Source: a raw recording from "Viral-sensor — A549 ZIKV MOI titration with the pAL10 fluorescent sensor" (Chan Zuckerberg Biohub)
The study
A live-imaging set of A549 human lung adenocarcinoma cells carrying the fluorescent Zika-virus sensor pAL10, on a Dragonfly confocal. One uninfected well and three Zika-infected wells (MOI 5, 1 and 0.2) were filmed, 16 fields each. From general knowledge, not the record: flavivirus sensors of this kind are anchored in the endoplasmic reticulum and move into the nucleus once cut by the viral protease.

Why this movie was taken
It is one field of the MOI 0.2 well (06), the lowest dose of the titration, and was not chosen for what it shows. Left panel: fluorescence, white = pAL10. Right panel: label-free phase of the same field, one plane. 100 frames, 30 min apart, 0 to 49.5 h after the first frame; time since infection is not recorded. 0.412 µm per pixel, each panel about 211 µm wide. Fluorescence is a projection that may not span the cells' whole depth, shown with gamma 0.7 and fixed contrast; bright parts can saturate. Bleaching, drift and focus are uncorrected. Fields of one well may overlap, so they are not independent replicates.

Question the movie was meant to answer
Does the sensor's location or brightness, or the cells' appearance, change over time at this dose, and if so in which cells and when?

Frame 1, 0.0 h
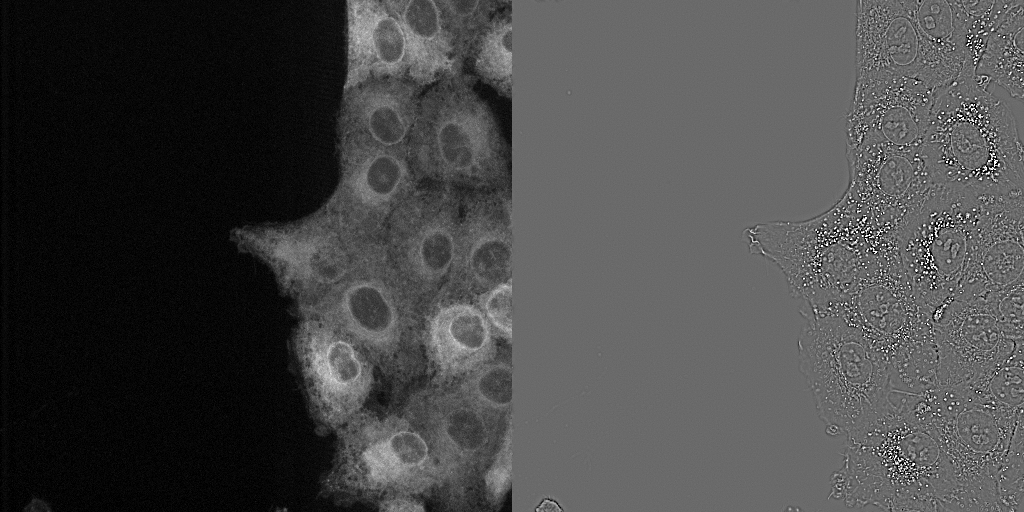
These A549 cells, a lung epithelial line, form a sheet with a free edge, and each carries pAL10, a reporter for Zika protease activity. In other work, flavivirus RNA is translated at the endoplasmic reticulum into one polyprotein, which the viral NS2B-NS3 protease and host enzymes cut into working proteins. Sensors of this type sit tethered to that membrane until the protease frees a fragment that enters the nucleus, so nuclear signal should report viral protein production rather than virus entry. At a nominal MOI of 0.2, random delivery would infect roughly one cell in five at first, leaving the others to be reached by progeny virus.

For now the sensor looks uncut in every readable cell: pAL10 fills a reticular cytoplasm and outlines the nuclear envelope, which is continuous with the ER, while nuclei stay darker. Cells differ severalfold in brightness, probably through unequal expression, so each nucleus must be judged against its own cytoplasm. The cells are flat and spread, with visible nucleoli and refractile perinuclear granules, probably lipid droplets or lysosomes. One edge cell extends a tapered protrusion into the open space, suggesting motility. None of this excludes early infection, before enough protease accumulates.

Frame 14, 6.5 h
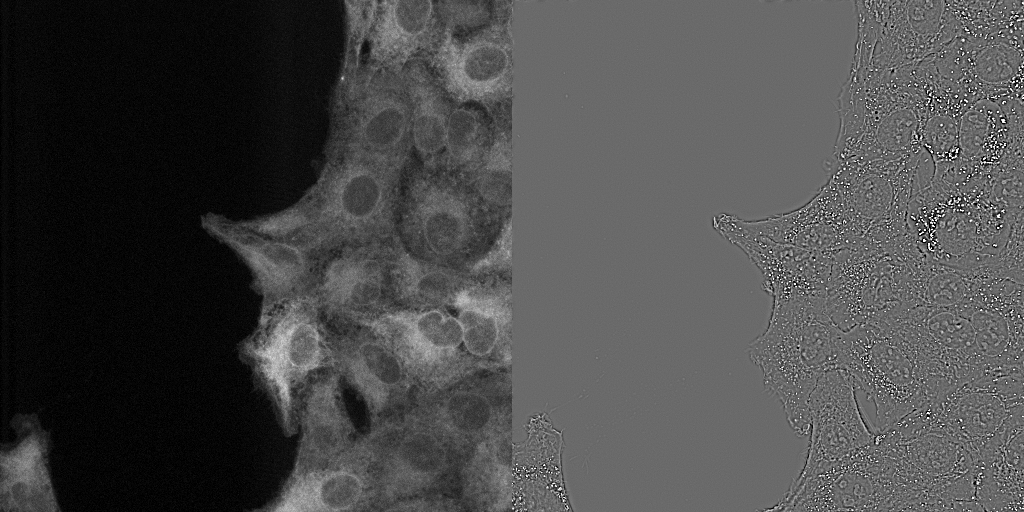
The sheet is proliferating and remodelling its edge, with no clear sign yet of sensor release. At least two cells divide. An interior cell rounds up by 2 h on retraction fibres and gives way to two smaller nuclei by 3 h. A large cell near the edge has lost its nuclear outline at 3 h, pAL10 surrounding a ragged dark area that is probably condensed chromosomes, and two daughters occupy its place by 4.5 h. The protruding edge cell then looks mitotic too, retracting to leave fibres at 4.5 h and respreading by 5.5 h, probably as two daughters.

When the nuclear envelope opens, pAL10 still avoids the chromosome region, as expected of a reporter held on ER membrane. Envelopes re-form around nuclei no brighter than their cytoplasm, so division alone does not mimic cleavage here. The edge reaches slightly farther out, and another cell spreads in from the opposite side. Active cycling suggests little viral damage so far, but cannot identify uninfected cells.

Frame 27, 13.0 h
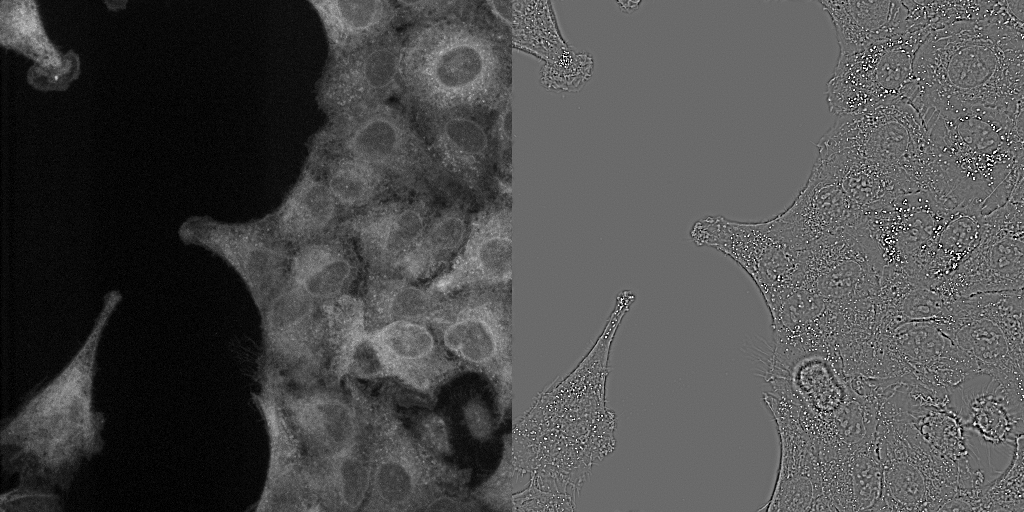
The sheet keeps cycling and spreading, still with no convincing release of pAL10 into nuclei. An interior cell, flat at 8.5 h, is two compact daughters on retraction fibres at 10 h, largely respread by 11 h. An edge cell follows, with daughters at 12 h that flatten within the next hour, and a large interior cell leaves two rounded daughters at 13 h. A fourth cell, beside the edge, has rounded into a constricted shape with fibres left at the margin, probably in cytokinesis. It hardly shows in fluorescence, perhaps because it lies above the imaged depth, so its weak signal is not evidence of sensor loss.

The bright edge cell crawls along the margin, trailing fibres, and leaves the field, so local dimming there is migration. Cells across the gap extend and retract protrusions. In the bright neighbouring pair, nuclear signal comes close to that of the cytoplasm, but distinct envelope rims persist and there is no clear accumulation. Infection therefore remains undetected, not excluded.

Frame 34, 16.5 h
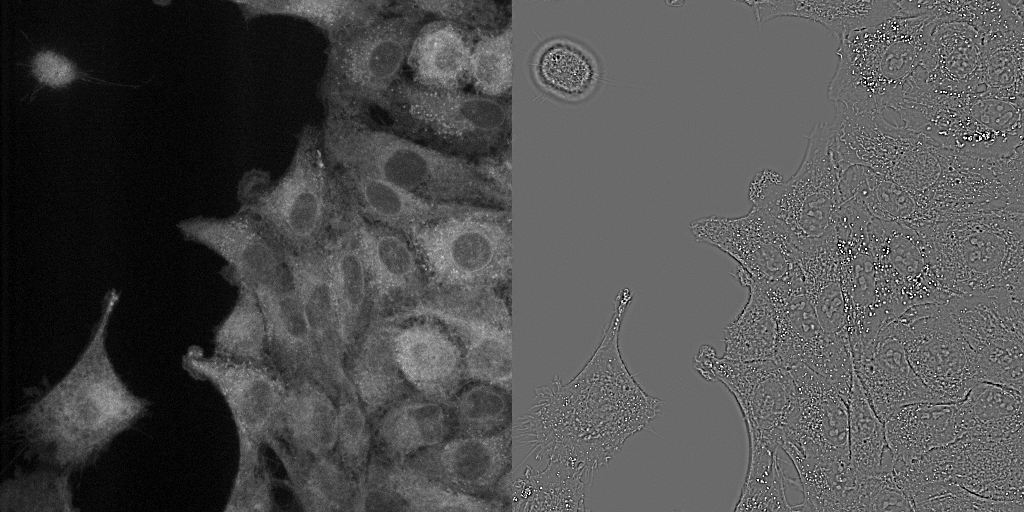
The sheet keeps dividing, and one interior cell now becomes the first candidate for pAL10 release. That cell, half of the bright pair, has a clear nuclear rim until about 15 h. By 16.5 h it is compact and its nucleus is about as bright as its cytoplasm, while neighbours keep darker nuclei. Viral protease could be freeing the sensor, but thickening or early mitotic rounding could also blur this contrast. A lasting nuclear signal once it flattens would favour cleavage.

The constricted cell noted before did complete cytokinesis: its daughters pull apart by 14 h, and the edge one shows pAL10 as it respreads, so its earlier dimness was not sensor loss. The large bright interior cell rounds by 15 h, with pAL10 excluded from a probable chromosome region, and leaves two compact daughters by 15.5 h. Across the gap, a migrating cell rounds abruptly at 16 h onto retraction fibres, probably entering mitosis, though detachment or death remains possible. Several cells near the edge elongate, probably from crowding and migration.

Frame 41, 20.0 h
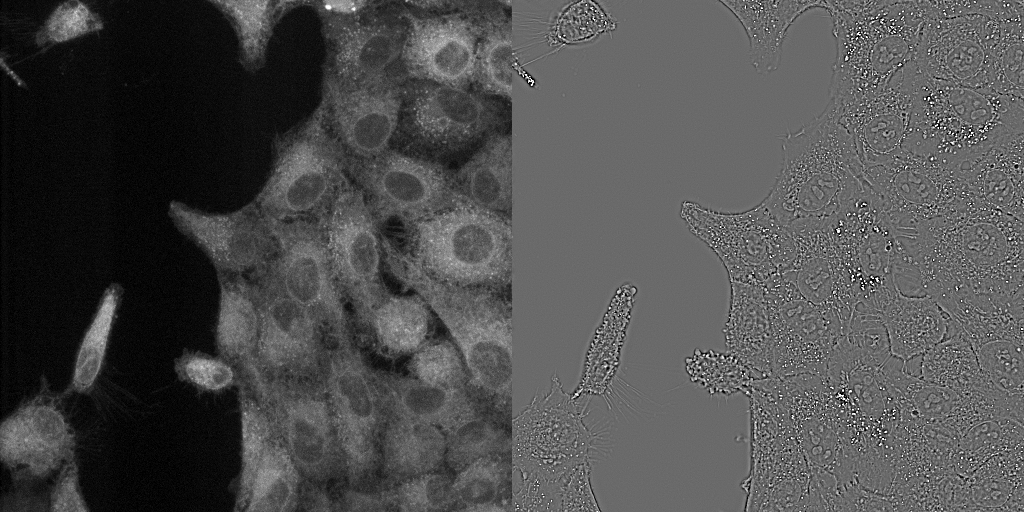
The candidate for pAL10 release proves negative and then divides, so infection still has no convincing signature. Its blurred nucleus is darker and rimmed again by 17.5 to 18.5 h, well before it rounds, so thickening explains the blur better than cleavage or mitotic rounding. It rounds by 19.5 h with pAL10 excluded from a compact chromosome region, and leaves two compact daughters by 20 h. Other cells in the sheet also divide, and the rounded cell across the gap proves mitotic, with two daughters at 17 h.

The migrating cell and an edge cell touch at 17 h and stay joined through 18 h. By 18.5 h the migrating cell has rounded onto retraction fibres with dark chromosome regions inside it, while the edge cell still reaches toward it. By 19 h the migrating cell is two daughters, one slender and one rounder, so mitotic rounding explains its withdrawal. The edge cell then pulls back onto its own fibres, shrinks and blebs; loss of its partner's support, active retraction or early injury could explain this. Compaction probably concentrates pAL10 in these small cells, since both the slender cell and the edge cell keep a darker nucleus at 20 h.

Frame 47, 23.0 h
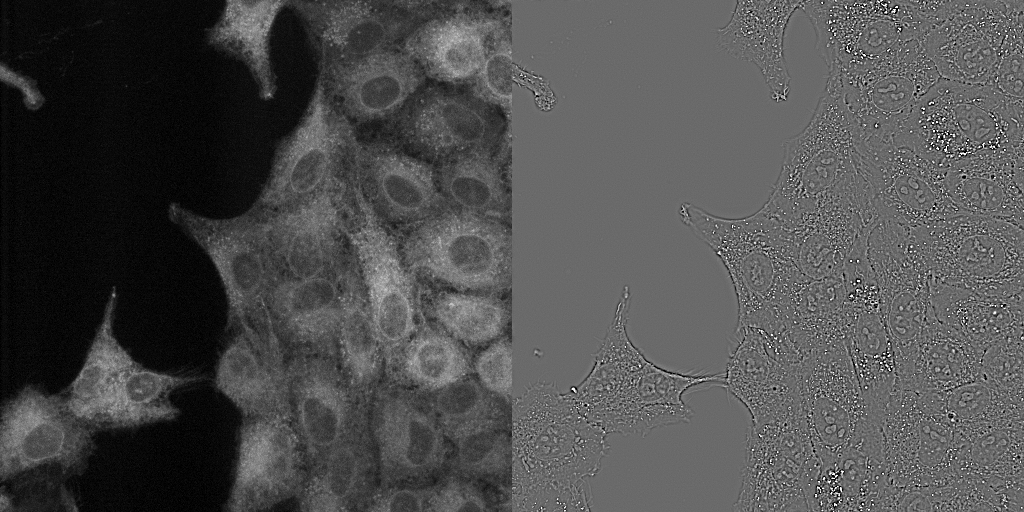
The shrunken edge cell turns out to be viable and motile. It re-elongates from its compact, blebbing state by 21 h and crosses to the slender cell on the other side of the gap, which makes early injury an unlikely reason for its earlier retraction. The slender cell fans out a broad lamella by 21.5 h and the two touch at 22 h. By 23 h the former edge cell lies against its new partner, with only thin trailing processes reaching back to the sheet. As both spread, pAL10 dims over their bodies while their nuclei stay rimmed and darker, which supports compaction as the cause of their brightness.

The compact daughters of the earlier candidate pass a similar test. One lengthens into a spread cell with a darker, rimmed nucleus; the other stays compact and harder to judge. Beside them, another cell rounds at 22 h and leaves two daughters by 22.5 h. The sheet is thus still cycling, with no convincing sensor release.

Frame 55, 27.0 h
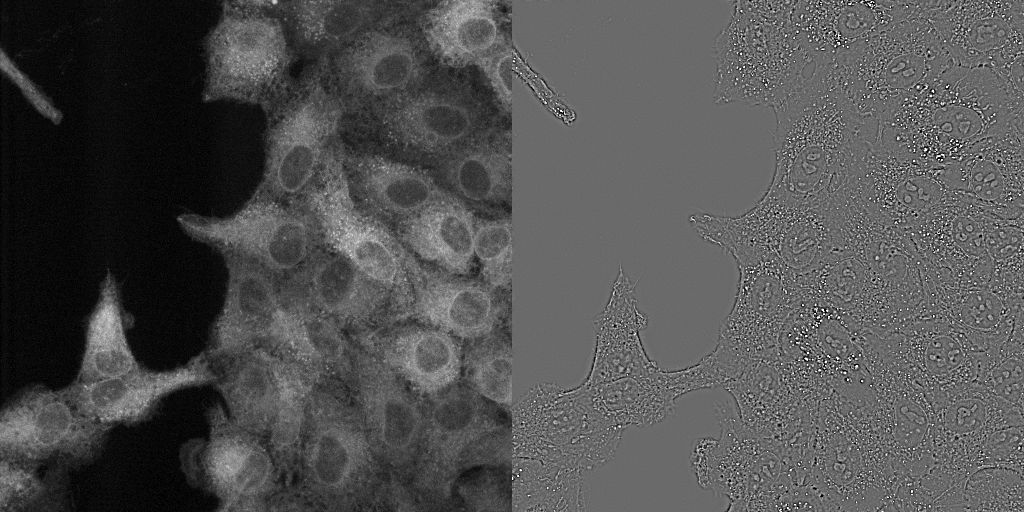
The sheet is still dividing and closing gaps, and the nuclei that were hard to judge now argue against sensor release. Two cells round by 24.5 h, pAL10 surrounding a dark, probable chromosome region, and each leaves two daughters by 25 h. The interior pair respreads with darker, rimmed nuclei by 27 h. Of the edge pair, one slips back among its neighbours while the other pushes a ruffling lamella into the open space.

A compact bright cell has a nucleus nearly as bright as its cytoplasm at 23 h, but a distinctly darker one by 26.5 to 27 h. In its elongated neighbour that contrast blurs around 25.5 h, then returns. Cleaved sensor would be expected to keep accumulating in the nucleus, so changing cell thickness or overlap is likelier.

The pair across the gap loses its thread to the sheet by 24.5 h, then regrows a broad process that reaches it again by 27 h. An upper migrating cell also joins the margin. Early infection remains possible.

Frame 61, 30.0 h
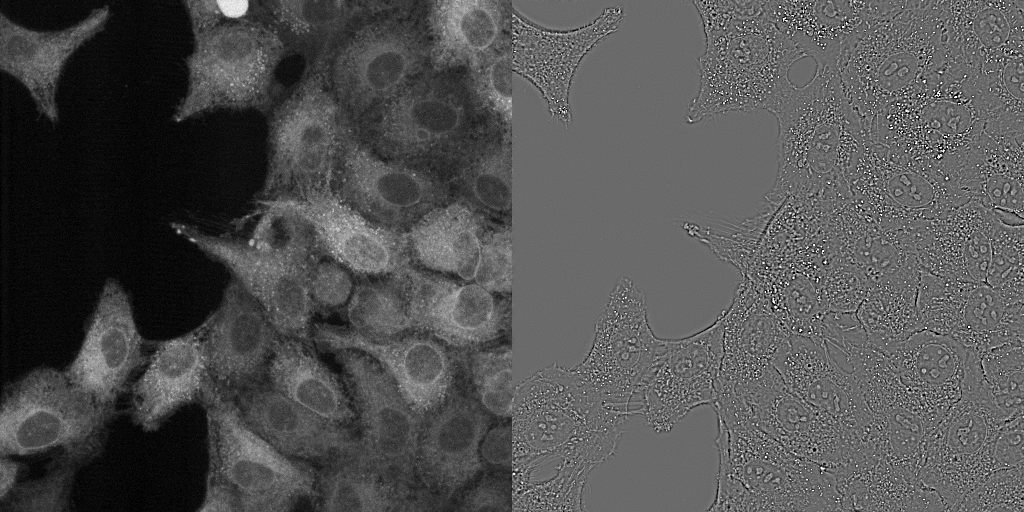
The sheet is still dividing and spreading, without lasting nuclear pAL10. An interior cell rounds at 29 h, pAL10 surrounding a dark, probable chromosome region, and leaves two daughters by 29.5 h; one is still round at 30 h. The protruding edge cell follows: its nuclear region looks enlarged at 29.5 h, by swelling or overlap, and by 30 h it has contracted onto retraction fibres around a small dark area, probably in mitosis. The neighbour behind it, with its own rimmed nucleus, already runs into the tapered protrusion.

Across the gap, the pair separates. One cell shifts its body along the process toward the sheet and by 30 h is linked to its partner mainly by thin fibres. Its nucleus, rimmed and darker at 29.5 h, now nearly matches its cytoplasm. Compaction is likelier than cleavage, but it needs following.

A very bright round body is present at the upper sheet margin from about 28 h and persists. That outlasts the rounding seen in most divisions here, so a dying or detached cell is possible, but its cause cannot be read. Nearby, a slender migrating cell fans out into a two-pronged lamella.

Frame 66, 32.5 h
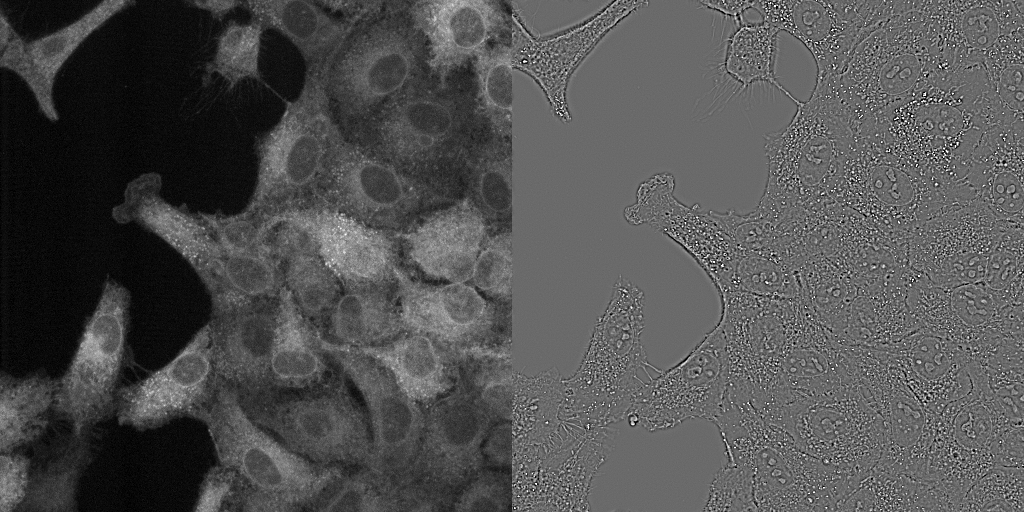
The sheet is still remodelling its edge, and two bright interior cells now deserve following as candidates for pAL10 release. In the granular one, the nuclear rim visible at 30 h is lost at 31 h, when the cell thickens and its nucleus matches its cytoplasm; at 32.5 h the two are still close. Its compact neighbour blurs too. Neither rounds as a dividing cell would, but thickening or overlap has blurred such contrasts before, so only persistence would favour cleavage.

The protruding edge cell probably divided. By 32.5 h a small rimmed nucleus lies on one side of the place where it contracted and a less distinct one on the other, although overlap prevents tracing both daughters with certainty. The neighbour behind it, whose rimmed nucleus was there before the contraction, takes over the protrusion and drives a ruffling lamella into the gap from 31 h.

At the upper margin, a spread cell rounds between 31.5 and 32 h onto a fan of retraction fibres. By 32.5 h it is smaller and angular, and a second fibre-fringed body lies beside it at the limit of the field, so it too probably divided. The very bright round body leaves view then. Across the gap, the cell reaching the sheet regains a rimmed, darker nucleus, supporting compaction.

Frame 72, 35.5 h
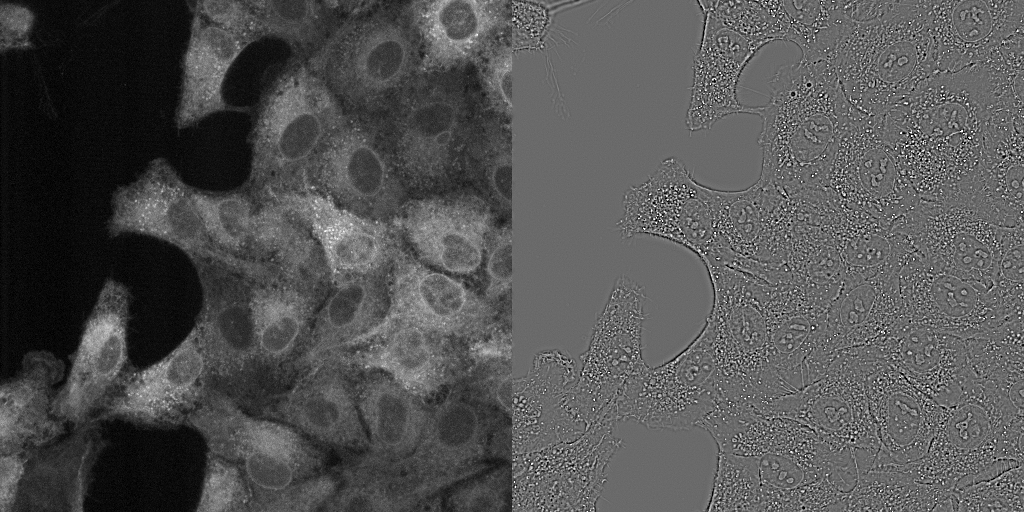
The two candidates for pAL10 release now weaken, because their nuclear contrast returns. The granular cell regains a rimmed nucleus and its compact neighbour a distinctly darker one by 35.5 h. Thickness or overlap explains such reversal better than accumulating cleaved fragment. A bright spread cell below them now has a nucleus close to its cytoplasm, but similar blurring has proved transient, so it only needs following.

At the edge, the leading cell explores before it commits. Its thin ruffle collapses by 33 h, re-forms, points to one side at 34 h and the other at 34.5 h, then gives way to a broader front. Two nuclei lie behind the protrusion at 33.5 h. The larger, belonging to the leading cell, moves roughly 20 µm forward by 34.5 h, probably pulled or pushed by the cytoskeleton, while the smaller stays behind, as expected if it belongs to a recent daughter.

The small upper cell respreads within half an hour and bridges to the sheet, as newly divided cells here usually do. The two-pronged migrant contracts abruptly between 34 and 34.5 h into a compact, spindle-shaped body, leaving long fibres where its prongs had been, and has mostly left the field by 35.5 h. Mitotic entry or a loss of adhesion could each explain that.

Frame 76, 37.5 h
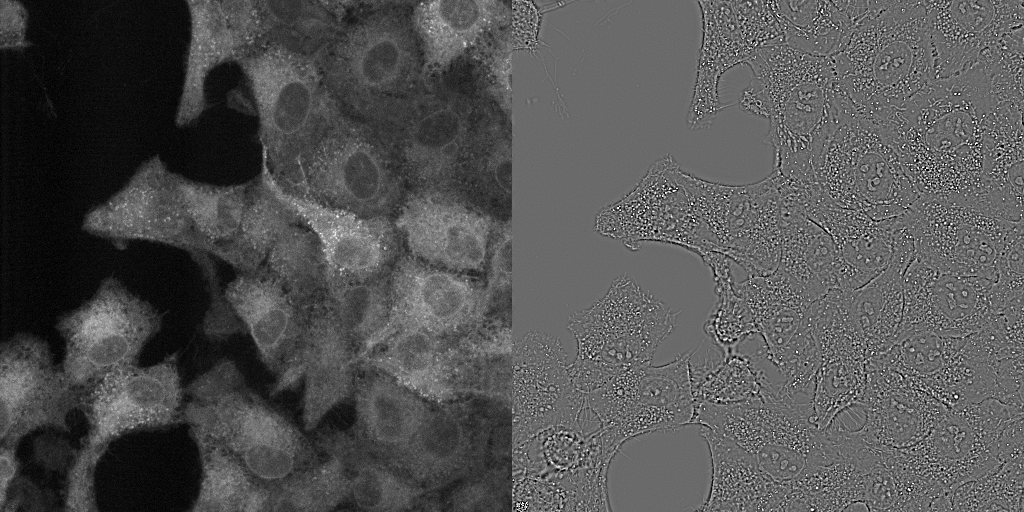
The sheet opens briefly where a dim edge cell divides. That cell is flat, with a dark, rimmed nucleus, at 36.5 h. It has narrowed and lost a clear nuclear outline by 37 h, as expected when the nuclear envelope breaks down. By 37.5 h it is two thick, granular, angular bodies joined by a thin strand, the form of late cytokinesis, with fibres left across the spaces it vacated. No pAL10 accumulates in its nucleus beforehand, and none of this points to viral protease.

Another dim cell, across the gap, has rounded by 37.5 h, probably for mitosis, with death the alternative. Its neighbour fans out from a narrow shape while keeping a rimmed nucleus, and the protruding edge cell replaces a brief ruffle at 36.5 h with a pointed front.

The granular former candidate stretches a tail toward the margin as it flattens. Its nucleus is rimmed and now holds only about two thirds of the cytoplasmic signal, roughly what it did at 27 h before the contrast faded, so cleaved sensor has not been accumulating there. The bright cell flagged below it remains hard to judge.

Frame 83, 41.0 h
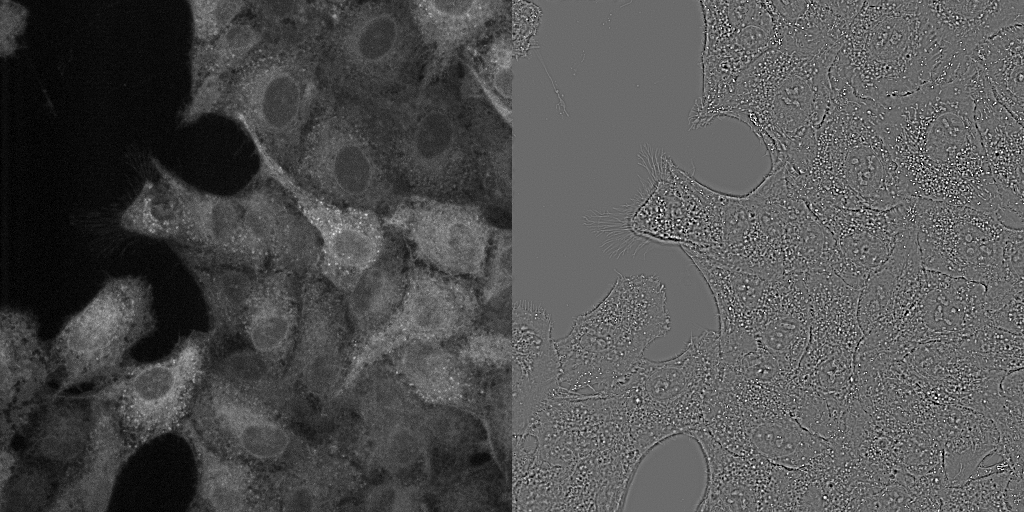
The opened edge heals as the two daughters of the dividing cell respread. By 38 h they are separate bodies, and by 38.5 h each is flat with a darker nucleus. They fill the split by about 40 h. The rounded cell across the gap also flattens by 39 h with a darker nucleus, which argues against death and fits mitosis, though I cannot clearly count its daughters.

The protruding edge cell broadens its front at 40 h, then collapses between 40.5 and 41 h onto a fan of retraction fibres. A dark, uneven area persists inside it, so mitotic entry is likely, with loss of adhesion the alternative. Across the gap, one cell's pointed process reaches the sheet while its nucleus stays rimmed and darker; its partner elongates and its nucleus blends into the cytoplasm.

In the granular cell, nuclear pAL10 stays about a quarter to a third below the cytoplasm. Its contrast has therefore held for several hours, which counts against sensor release, while its cytoplasmic puncta remain prominent.

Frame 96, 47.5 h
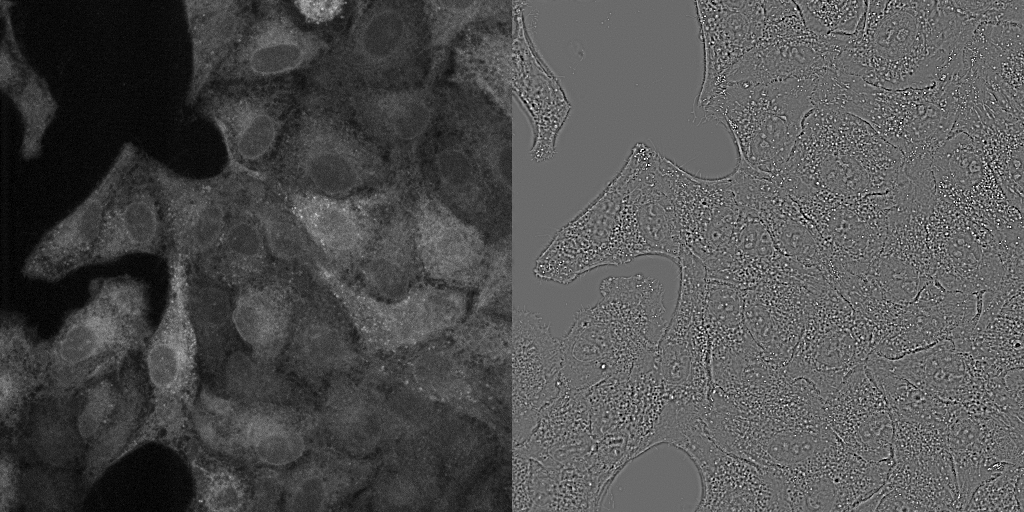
The sheet divides at several places while it spreads. The protruding edge cell is one of them: by 42 h an angular outer daughter is separated from a granular inner one by a fibre-crossed cleft; they press together by 43 h and respread, with rimmed, darker nuclei in both by 46.5 h. The division lengthens the protrusion as the outer daughter spreads forward.

An upper margin cell contracts at 43 h, opening the edge, with pAL10 excluded from a dark, probable metaphase plate. Two daughters are apart by 43.5 h, and by 45.5 h they have flattened with clear nuclear rims and refilled the opening. A large dim interior cell follows, ragged and dark at its centre at 44.5 h and two compact daughters at 45 h, which respread with darker, rimmed nuclei by 47.5 h.

Across the gap, the bright cell stretches into the sheet with a darker nucleus, and its partner's nuclear contrast returns by 42 h. The granular cell shortens its tail and keeps a rimmed nucleus, at about 60 to 85% of its cytoplasmic signal, so it no longer looks like a case of release. A bright, rough-edged round cell comes into view at the upper field limit at 45.5 h and is still round at 47.5 h, longer than the divisions here take, so death or arrest is likelier than normal mitosis.

